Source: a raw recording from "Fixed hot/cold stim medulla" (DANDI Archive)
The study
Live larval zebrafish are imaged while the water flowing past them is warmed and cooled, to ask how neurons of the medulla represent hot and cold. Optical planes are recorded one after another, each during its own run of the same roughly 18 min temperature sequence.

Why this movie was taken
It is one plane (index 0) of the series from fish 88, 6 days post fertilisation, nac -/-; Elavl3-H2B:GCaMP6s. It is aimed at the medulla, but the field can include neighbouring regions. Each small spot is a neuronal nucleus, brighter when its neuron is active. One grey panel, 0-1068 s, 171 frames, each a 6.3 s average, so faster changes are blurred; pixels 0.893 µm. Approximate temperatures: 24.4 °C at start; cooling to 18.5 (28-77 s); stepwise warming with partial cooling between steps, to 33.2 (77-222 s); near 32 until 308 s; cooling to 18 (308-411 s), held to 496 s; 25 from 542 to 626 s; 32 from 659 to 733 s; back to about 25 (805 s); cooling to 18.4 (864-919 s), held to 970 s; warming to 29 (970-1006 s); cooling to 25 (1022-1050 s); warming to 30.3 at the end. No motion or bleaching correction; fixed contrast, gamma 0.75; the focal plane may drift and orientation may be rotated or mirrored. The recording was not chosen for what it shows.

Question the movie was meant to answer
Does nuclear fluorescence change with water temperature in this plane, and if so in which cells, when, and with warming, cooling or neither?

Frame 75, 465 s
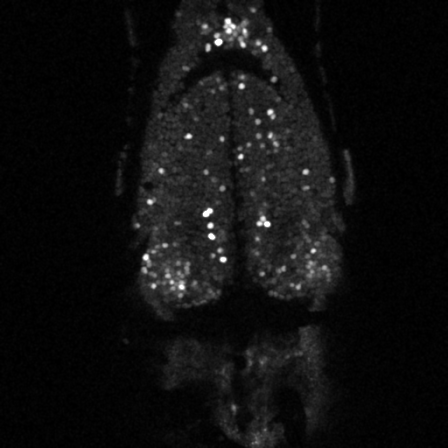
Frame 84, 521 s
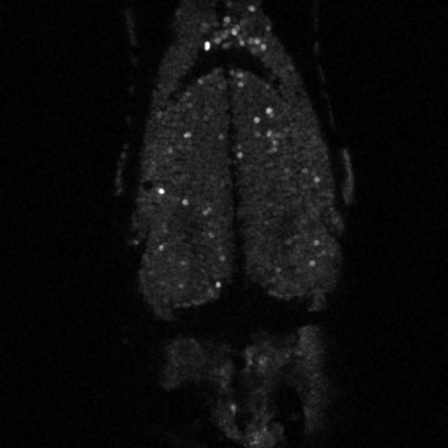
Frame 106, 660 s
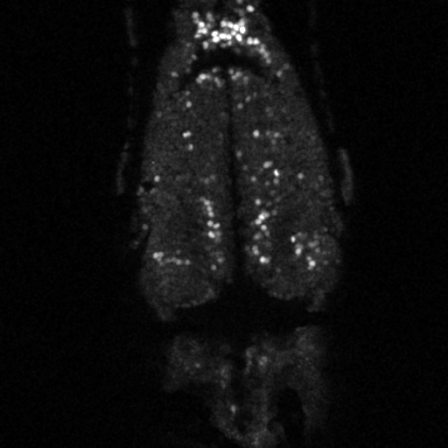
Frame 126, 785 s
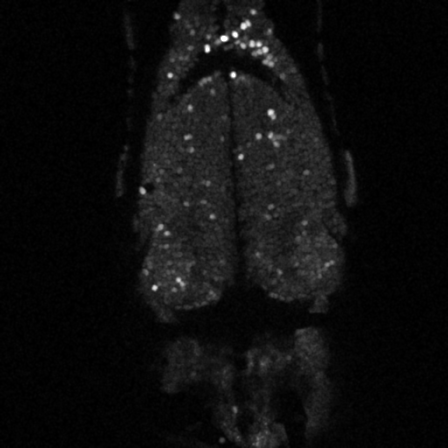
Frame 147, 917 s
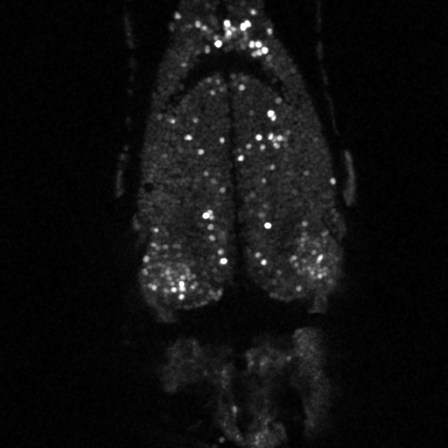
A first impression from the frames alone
At the same 25 °C, cold-preferring neurons are brighter after heat than after cold. Seen: at 578-609 s, about 25 °C reached from cold, the close pair and its row are modest and the lobes nearly silent. At 823-854 s, about 25 °C reached from heat, the pair is clearly brighter, its row is stronger at 823 s, and many lobe nuclei are lit at 823 s. At 521 s, in water still colder than 25 °C but warming, the pair is also dimmer than at 823 s. The summary read these cells as reporting temperature level; a pure level code should not depend on history. Inference: they may encode temperature relative to an adapted reference, rebound from heat inhibition, or follow cooling with slow decay.

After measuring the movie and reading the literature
Cold-responsive neurons differ at two 25 °C visits
In one recording of one larval zebrafish, 114 of 147 cold-preferring spots were brighter at 25 °C when the water had just cooled to it than when it had warmed to it, which fits cells that also report recent temperature change, although two briefer visits near 25 °C did not clearly repeat the difference.

What counts against this comes first. Each history was presented once, in one well-focused plane of one fish. Two briefer visits near 25 °C do not clearly repeat the split: after a short cold dip (108-130 s) cold-tuned spots were not low, and after 29 °C (1043-1056 s) only 83 of 147 exceeded the after-cold level. No other movie opened is a clean replicate.

For the two windows named, the observation holds. Cold-preferring spots were chosen without using those windows. At 25 °C reached from heat, 114 of 147 were brighter than at 25 °C reached from cold, 33 were not. The median rose from 0.18 to 0.51, and was 0.54 in the part slightly warmer than the first window; 405 untuned spots stayed level. The close pair, its row, the midline cell and lobe nuclei all show it. In the frames best matched for focus, 121 of 147 still rose, by a smaller median of 0.18 against 0.03 in untuned spots; those frames were 0.45 °C cooler, but pairs with the later frame warmer gave 108-118 of 147.

A fixed temperature code, fitted with both windows left out, predicts almost no difference in the population mean. Adding recent cooling or adaptation predicts most of it. Per spot, the derivative model wins in 107 of 147 but predicts only 0.08 of the 0.27 median difference. Responses fade during the first cold hold but not the second. So the reader's point that a pure level code is insufficient is supported here; the proposed causes are untested. The windows differ in time since the last ramp, and the second was still cooling slightly. Rebound, memory of heat and a slow reference cannot be separated.

The sign repeats in three other planes of fish 88 and in fish 91 and reverses in fish 85. In all five the focal plane differed between windows; among spots visible in both settings three of five remain positive. Focus change with temperature history is therefore a serious rival elsewhere and a probable contributor here. Frame averaging, gamma and clipping cannot create the rise; uncorrected axial motion could add to it.

The record contains no results and I found no paper (a check and searches). Nearest opened work is PMC10310322, with zebrafish neurons tuned to temperature change; PMC9946826 and PMC8374708 show adapting or change-driven cooling responses in mice. What remains new is one same-temperature comparison in fish cold cells: a modest new case of a known kind.

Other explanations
1) Static temperature level: about 10%. Against: predicts no difference, and the warmer 811-830 s window is still brighter. For: in 40 of 147 spots it predicts the held-out windows at least as well as level plus derivative. Thermal lag would act the opposite way (inference).
2) Focus change with temperature history: about 15% as the whole cause in the main movie; main problem in the other five. Against: matched frames keep 121 of 147 up and other spots do not move. For: the matched late frames give a smaller median (+0.18), and the after-heat window resembles the cold holds more (0.75-0.80) than the after-cold window does (0.69-0.70).
3) Slow change of state over the session or spontaneous events unrelated to temperature: about 10%. For: one presentation each, and cold-tuned and other spots were both raised in the first 130 s. Against: untuned spots equal in the two windows.
4) Cooling rate alone with slow decay: unlikely; fitted constants 115-273 s and poor held-out fit (main 0.176 vs 0.301, error 0.068).
5) Heat memory, rebound, or a reference adapting over minutes: a subset of the best explanation, about 10%; not separable.
6) Bleaching: would lower the later window (inference).

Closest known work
Nearest: PMC10310322 (MINE, eLife 2023; passages opened). Same: larval zebrafish brain imaging; cites neurons computing rate of temperature change, and reports forebrain clusters responsive to slow heating and slow cooling and a hindbrain cluster computing rate of heating. Differs: no same-temperature comparison from above and below in the passages read. What is left as new: 25 °C reached from both sides in cold-tuned cells of a recording aimed at the medulla, seen once.
PMC9946826 (Nature 2023; passages opened). Same: mouse cortical cooling responses follow change from the adapted temperature, and the paper says afferents and spinal neurons agree. Differs: species, region, fast stimuli.
PMC8374708 (Pain 2021; passages opened). Same: mouse lamina I cold cells adapt in stable cold. Differs: their response follows end temperature whatever the baseline. It cites a spinal study (Ran et al., not opened) finding change-driven cold responses.
PMC12151342 (PLoS Comput Biol 2025; passages opened): zebrafish swimming depends on the temperature derivative; behaviour and models, no cold-cell imaging.
PMC4843090 (insect review; passages opened): nothing on history in the passages read.

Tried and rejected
Static level code. Bleaching. Water-temperature mismatch. Duplicate spots (104 of 135 after removal). Other planes as clean replicates (rejected for focus). Mirror effect in warm-tuned cells: strong in planes 6, 12, 15, but those are focus-confounded; absent in the main movie; same sign as cold cells in fish 91. Extra 25 °C visits as confirmation: failed. A higher half-rise temperature on cooling from 32 °C than from 25 °C (21.8 vs 20.7; same order in the other fish 88 planes and fish 91, reversed in fish 85) fits adaptation but ramp rates differ. Processing: each frame averages 6.3 s, far shorter than the windows, so averaging cannot create the difference; contrast is fixed and I undid the 0.75 gamma; there is no projection; smoothing and 5-px boxes mix adjacent nuclei; clipping would shrink, not create, a rise; axial motion cannot be corrected from one plane. All 171 frames were used. Anatomical naming and 'rostral' not attempted.

